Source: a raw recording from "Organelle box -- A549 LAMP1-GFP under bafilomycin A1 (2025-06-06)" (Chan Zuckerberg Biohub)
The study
Live human lung adenocarcinoma A549 cells, endogenously GFP-tagged at LAMP1 (a lysosome marker), received bafilomycin A1 (5 or 50 nM), which blocks lysosomal acidification, or the vehicle DMSO, about 3 h or 20 h before imaging. Each of the six conditions has one well and nine fields; fields in a well may overlap and are not independent replicates.

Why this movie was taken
It is one recording of a collection made to compare the organelle marker across dose and treatment time; it was not chosen for what it shows and may be uneventful. Cells here are uninfected and got 50 nM bafilomycin A1 3 h before the first frame, so no untreated period is filmed. Top left: LAMP1-GFP. Top right: brightfield, one plane. Bottom left: nuclear stain. Bottom right: merge, GFP green, nuclei magenta. Spinning-disk confocal; 0.349 µm per pixel. Only four frames, at 3, 4.65, 5.65 and 6.65 h after treatment, so cells can move, divide or detach unseen between them. GFP is a maximum projection that may miss part of the cell depth. Display is gamma 0.7 with fixed contrast; bright parts can saturate. Bleaching, drift and focus are uncorrected.

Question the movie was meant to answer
Do the LAMP1-GFP signal, its distribution, or the cells and nuclei change between 3 and 6.65 h after 50 nM bafilomycin A1, and if so how?

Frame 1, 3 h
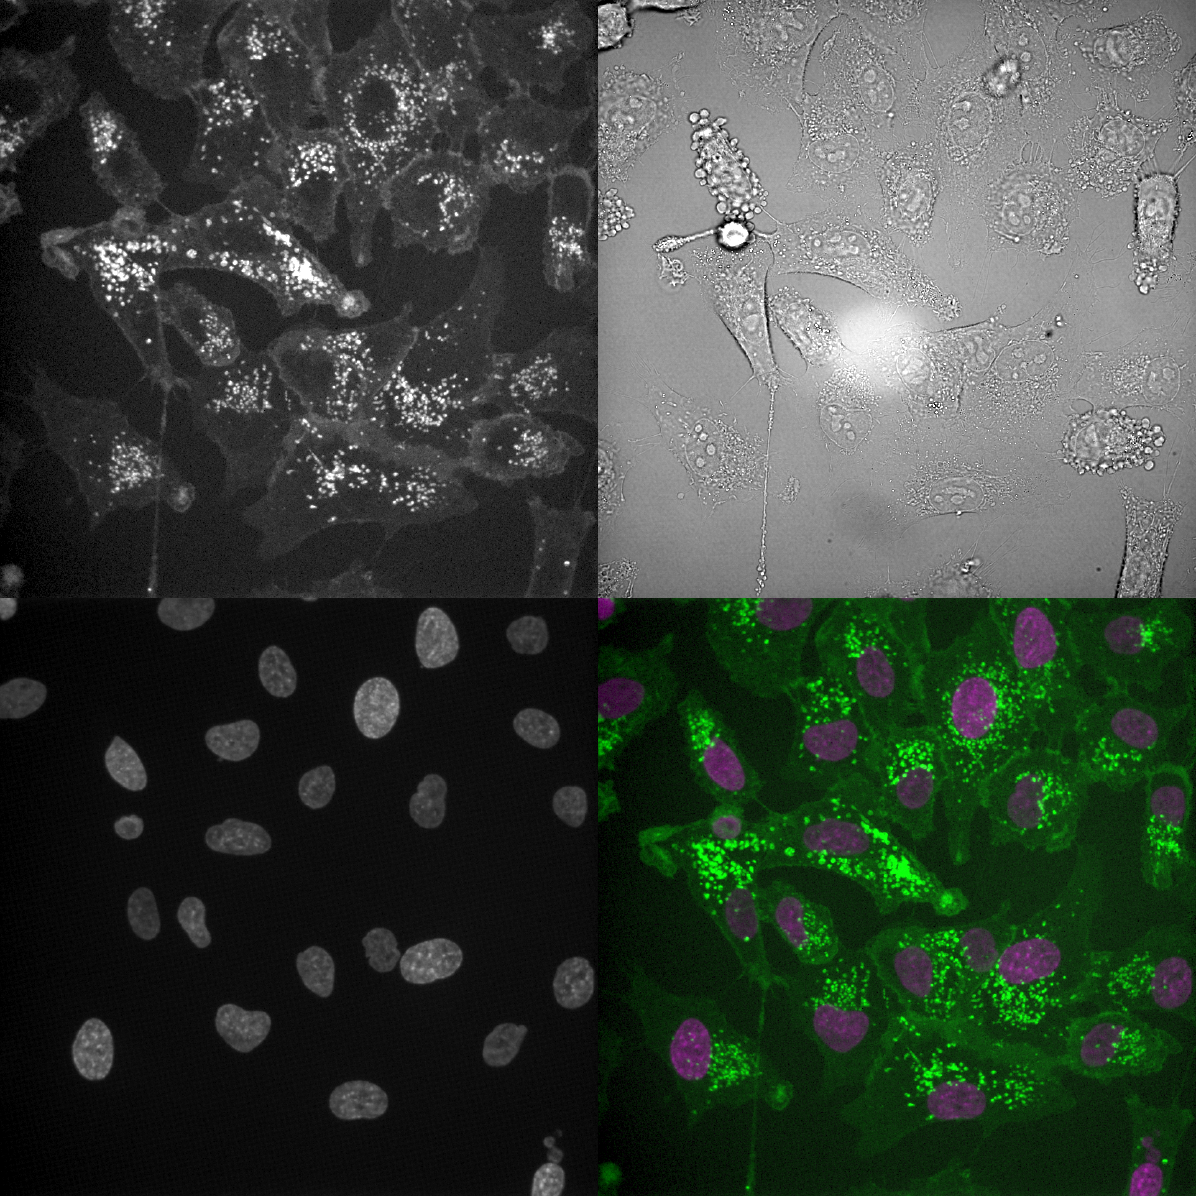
These A549 lung carcinoma cells carry GFP on their own LAMP1, a glycoprotein of the late endosome and lysosome membrane, so the reporter shows where those compartments are and not how acidic they are. Normally the V-ATPase pumps protons into the lysosome, activating its hydrolases so that endocytosed and autophagic cargo is digested. Bafilomycin A1 blocks that pump; in other cells, undigested cargo then builds up and lysosomes may swell, multiply or move. This recording asks whether such changes progress from 3 h onward.

At 3 h the cells still hold many discrete LAMP1 compartments, mostly gathered beside or around the nucleus, as expected when dynein draws lysosomes toward the microtubule-organising centre. A few lie far out in the cytoplasm, and fainter LAMP1 outlines the cell edges, probably a plasma membrane pool. Most cells remain spread with smooth, oval interphase nuclei, but several carry rounded blebs around their margins, and a compact, rounded cell with a small nucleus may be dying. Some nuclei are indented, and one near the edge of the field has small DNA-positive bodies beside it, possibly micronuclei or fragments. With no untreated frame, none of these features can yet be assigned to the drug.

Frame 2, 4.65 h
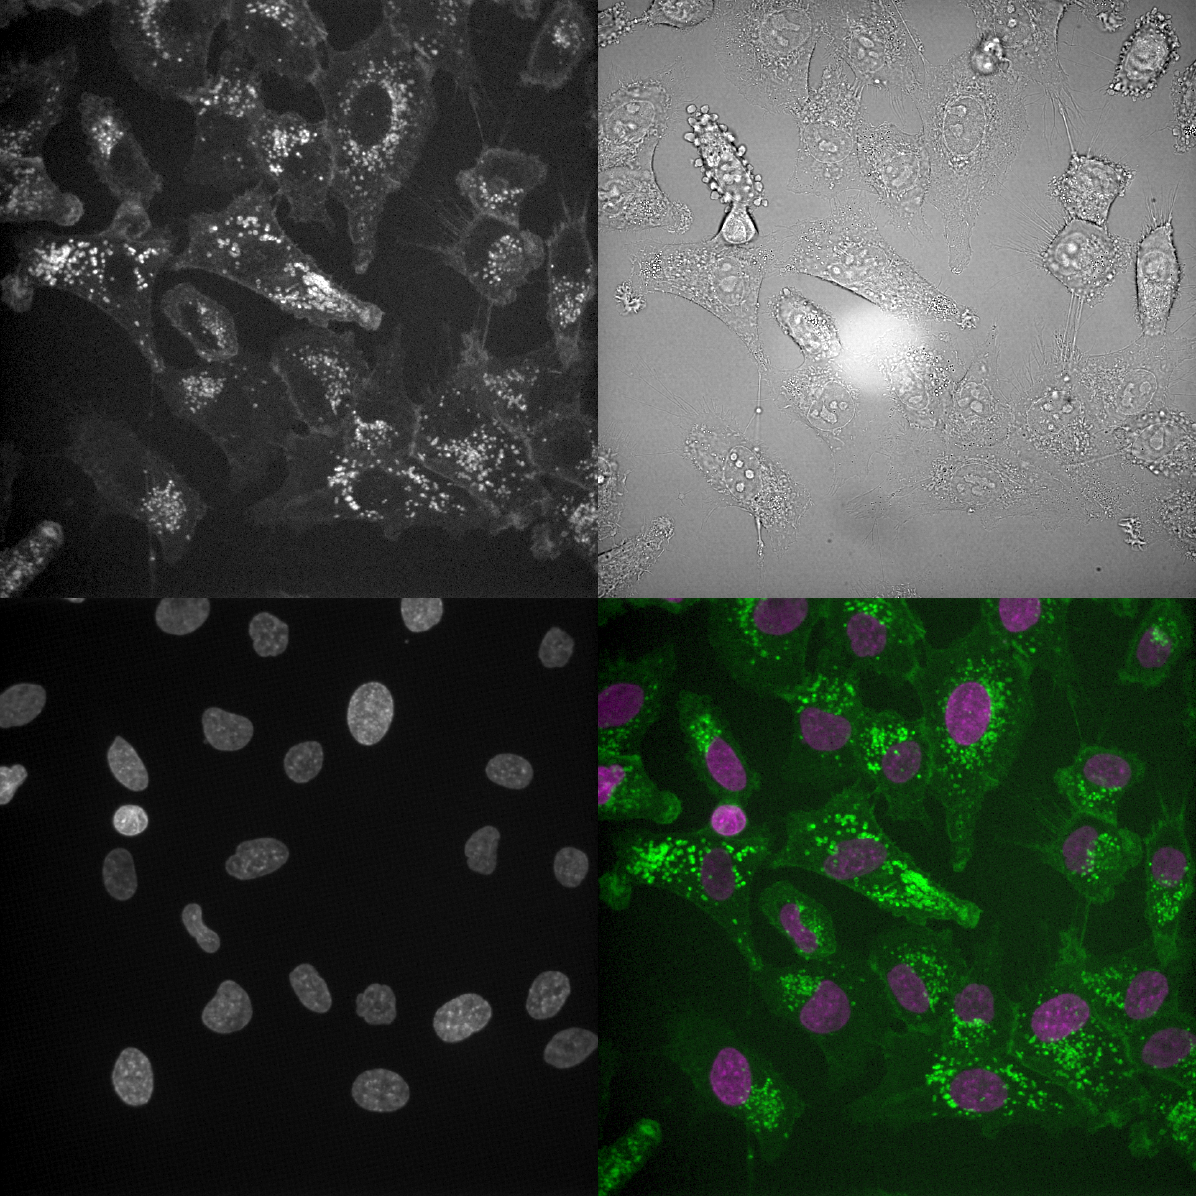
The lysosomes keep their overall organisation over this interval while the cells around them move and change shape. Most cells still gather LAMP1 compartments beside or around the nucleus, with no field-wide dispersal or clear swelling. Puncta are about a quarter dimmer, but DMSO-treated fields of this experiment dim by a similar amount, so bleaching or focus is more likely than a drug effect. Two neighbouring elongated cells have drawn apart: one packs many compartments into its tapering end, while the other now holds them mainly in an outlying arm, probably because transport and cell shape changed together. One small cell's nucleus is more deeply bent, with lysosomes in the hollow.

On the opposite side of the field, two cells, probably present before as broader ones, have become compact and adjoin each other, leaving thin retraction fibres that suggest they pulled in while still adherent. Blebbing changes hands between cells: the most heavily blebbed one keeps its blebs, while an elongated cell beside the compact pair, probably the one blebbed at its end before, is now smooth, and a previously spread cell is newly blebbed. The suspect rounded cell has flattened into a pear shape against its blebbed neighbour and lost its long thin process; its nucleus looks wider, about 100 against 65 µm², as well as brighter. Re-adhesion that brings the nucleus into focus explains this better than chromatin condensation, so death is not supported here.

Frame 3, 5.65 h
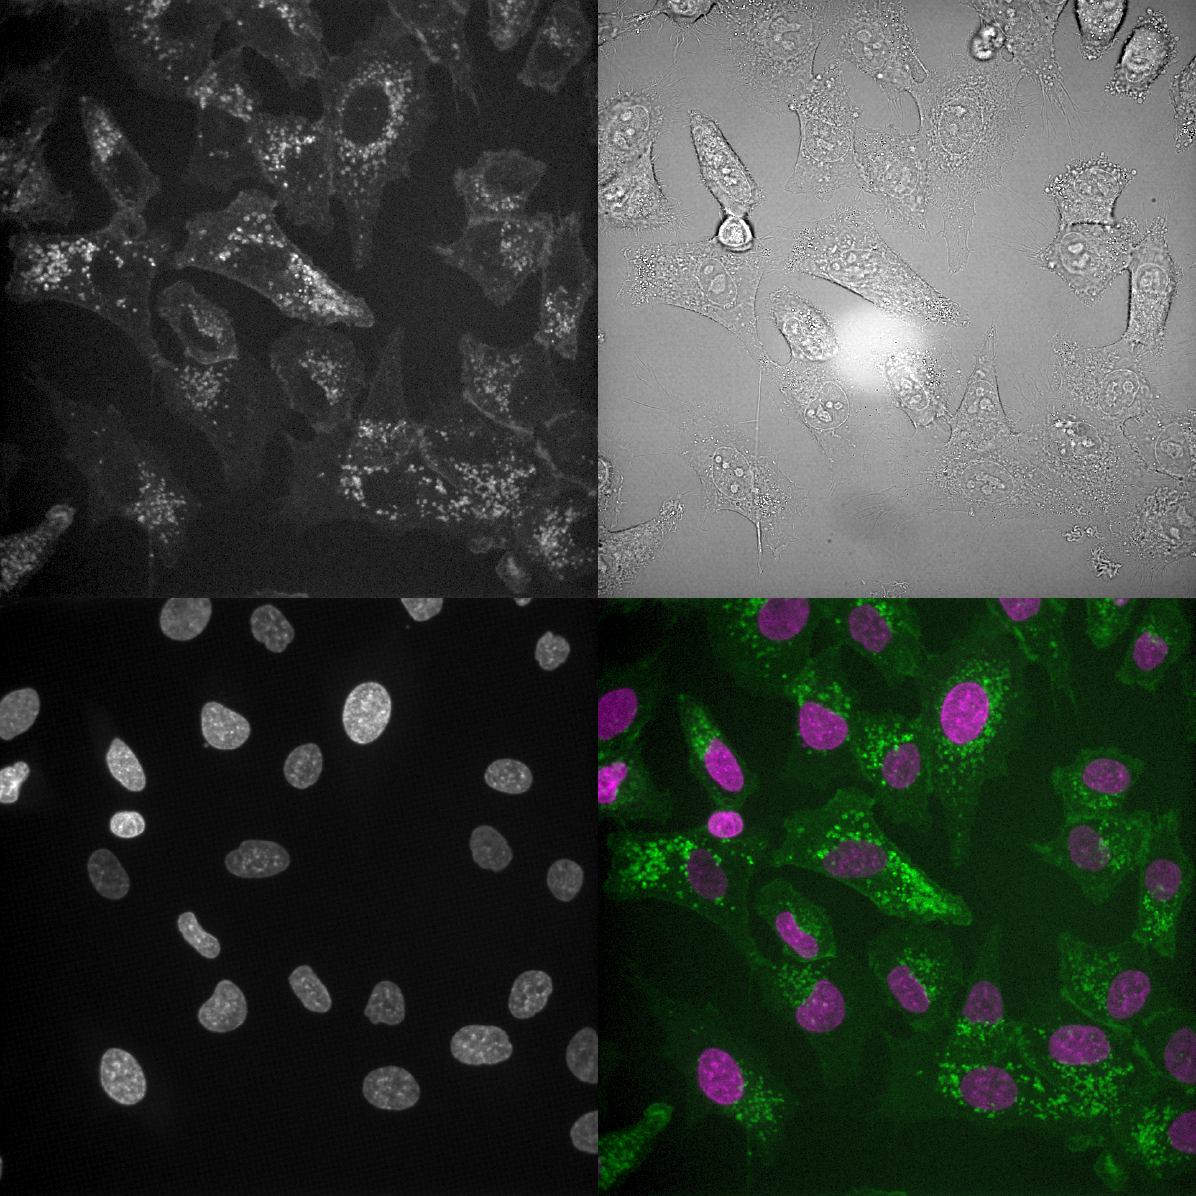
Blebbing has stopped in one cell but continues in others: the strongly blebbed elongated cell has regained a smooth, tapered outline, whereas the upper of the two compact neighbours and another cell nearby still carry blebs. In other cells a bleb rebuilds an actin cortex within about 10–30 s and is drawn back over 1–2 min [PMC4632591], so this cell has probably stopped making new blebs. Its blebbing was therefore reversible at this stage, though recovery of shape does not show that the cell is safe. The compact pair keep about the same combined footprint; the lower cell has become more angular and lost its long trailing fibres at one end, and the elongated cell beside them now touches it.

Lysosomes remain discrete and mostly perinuclear, without clear swelling. In the large tapering cell they stay packed in the taper; individual compartments are easier to tell apart mainly because the signal is less saturated, not because the cluster has dispersed. LAMP1 puncta are dimmer in many cells, as they are in DMSO fields, which points to bleaching or focus before protein loss.

Many nuclei are brighter, typically about 1.4-fold, while keeping the same area and interphase shape, probably from continued dye uptake or better focus; nuclei in DMSO fields brighten at least as much. The formerly rounded cell still has a compact, bright nucleus and its fate remains unresolved.

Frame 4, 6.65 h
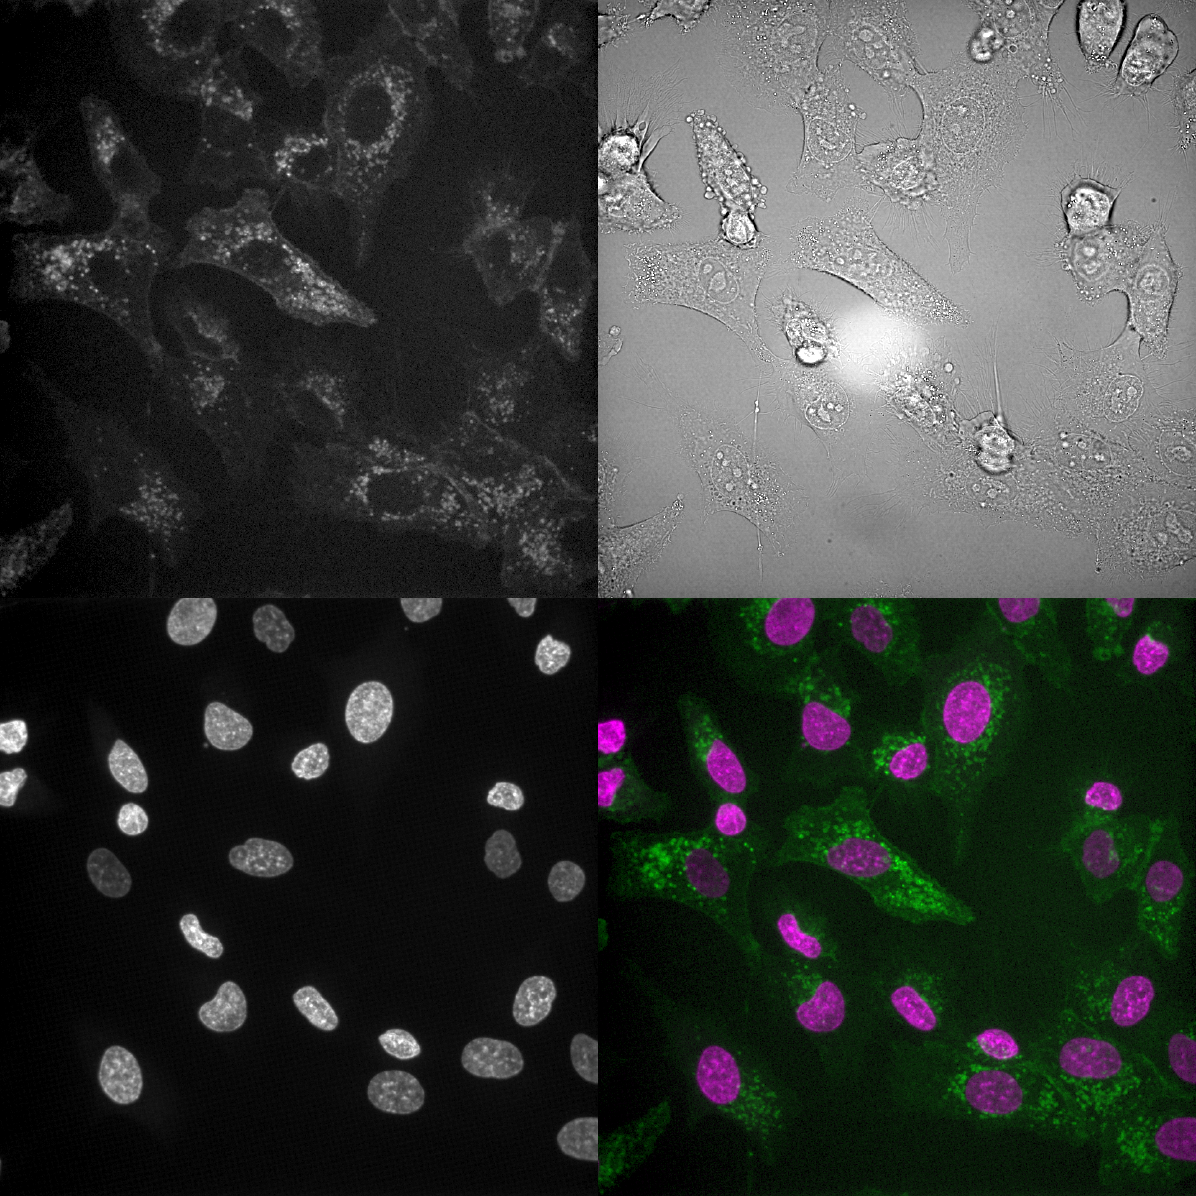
Several cells now pull in their edges and round up. The upper of the two compact neighbours, the small triangular cell and one at the field edge contract while still tethered by retraction fibres, probably through actomyosin tension and loss of adhesion. In the first two, nuclear area falls by more than a third, from about 160 to about 100 µm², while the DNA stain becomes 2.3 to 3.6 times brighter. Many spread neighbours keep their nuclear size and change less in brightness, so the nuclei probably compact or turn as these cells round. Shrinkage is not the whole cause, because total stain also rises, and two other nuclei, including the bent one, brighten about two-fold with little loss of area; dye entry or focus must contribute. None shows mitotic chromosomes or clear fragmentation, so neither division nor apoptosis is established.

The elongated cell touching the formerly rounded cell is blebbed again, with smaller blebs than at the start. A second blebbed cell has exchanged its many small blebs for one broad, smooth bulge, and the small cell with the bent nucleus has contracted and bears a bright, refractile rounded body at one end, possibly a large bleb.

In another contracting cell, LAMP1 compartments crowd around the nucleus as its cytoplasm shrinks. Elsewhere they remain discrete, without obvious swelling, but dimmer. Contraction is the clearest change to 6.65 h, but dimming, nuclear brightening and contracting cells also occur in DMSO fields, so it cannot be assigned to bafilomycin; light exposure is one possible shared cause.

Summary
LAMP1 marks the membranes of late endosomes and lysosomes, which normally digest cargo using acid supplied by the V-ATPase. Bafilomycin A1 blocks this pump, but LAMP1-GFP reports where the compartments are, not their pH or digestive activity. At 3 h the A549 cells held many discrete compartments, mostly beside or around the nucleus, and several cells were already blebbed. By 4.65 h cells had moved and changed shape: two elongated neighbours had separated, two compact cells trailed retraction fibres, a rounded cell had flattened again, and some cells lost blebs while another gained them. At 5.65 h one strongly blebbed cell became smooth while others stayed blebbed, and the compact pair kept about the same area. At 6.65 h several cells contracted, some with smaller and brighter nuclei, and the smooth cell blebbed again. Actomyosin tension probably drove these shape changes. LAMP1 signal dimmed over the series, but discrete perinuclear compartments persisted in most cells. No division or definite death was seen.

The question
The movie answers this partly. LAMP1-GFP puncta lose more than half their signal between 3 and 6.65 h, including in spread cells, but three DMSO fields (two at 3 h, one at 20 h) also lose roughly 55–65%, so bleaching, focus or another shared effect is likelier than loss caused by bafilomycin. Distribution changes only locally: compartments shift with cell shape in the separating pair by 4.65 h, and crowd around the nucleus of one contracting cell at 6.65 h. The tapering cell's cluster stays packed. No clear swelling or field-wide dispersal appears, though small changes could be missed as the signal dims; in HeLa cells too, bafilomycin left perinuclear clustering of endosomes largely unchanged [PMC12563051]. Cells and nuclei change more clearly, with blebbing that comes and goes and contraction most evident at 6.65 h. Nuclear brightening, blebbing and contraction also occur in DMSO fields. Nuclear shrinkage in the last hour was rare in the two 3 h DMSO fields and common in a second bafilomycin field, but was also seen after 20 h of DMSO; with one well per condition this cannot be attributed to the drug, nor can changes before 3 h be excluded.

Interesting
First, nuclei shrink and brighten in several contracting cells at 6.65 h, two of them by more than a third in area, while many spread neighbours keep their size. Total stain rises too, so compaction is not the only cause; dye uptake or focus must add to it. This could be reversible compaction during rounding, early death or light damage. I am confident of the association, not its cause. Longer imaging with caspase and membrane-integrity probes, plus more DMSO wells and unilluminated fields, would separate these.

Second, one elongated cell is blebbed at 3 and 4.65 h, smooth at 5.65 h and blebbed again at 6.65 h. Single blebs last only a minute or two in other cells [PMC4632591], so the cell probably switches between blebbing and quiet periods. The reversal is clear, the mechanism is not. Since DMSO cells also bleb and recover, the drug is not needed. Minute-scale imaging of actin and myosin, with ROCK inhibition, would test this.

Third, one small cell keeps lysosomes in its nuclear hollow as its nucleus bends and later brightens. A centrosomal lysosome cluster may press on the nucleus, or both may reflect cell shape; I am moderately sure of the association and unsure of causation. Three-dimensional imaging with centrosome and lamin markers, then dispersing lysosomes, would test it.

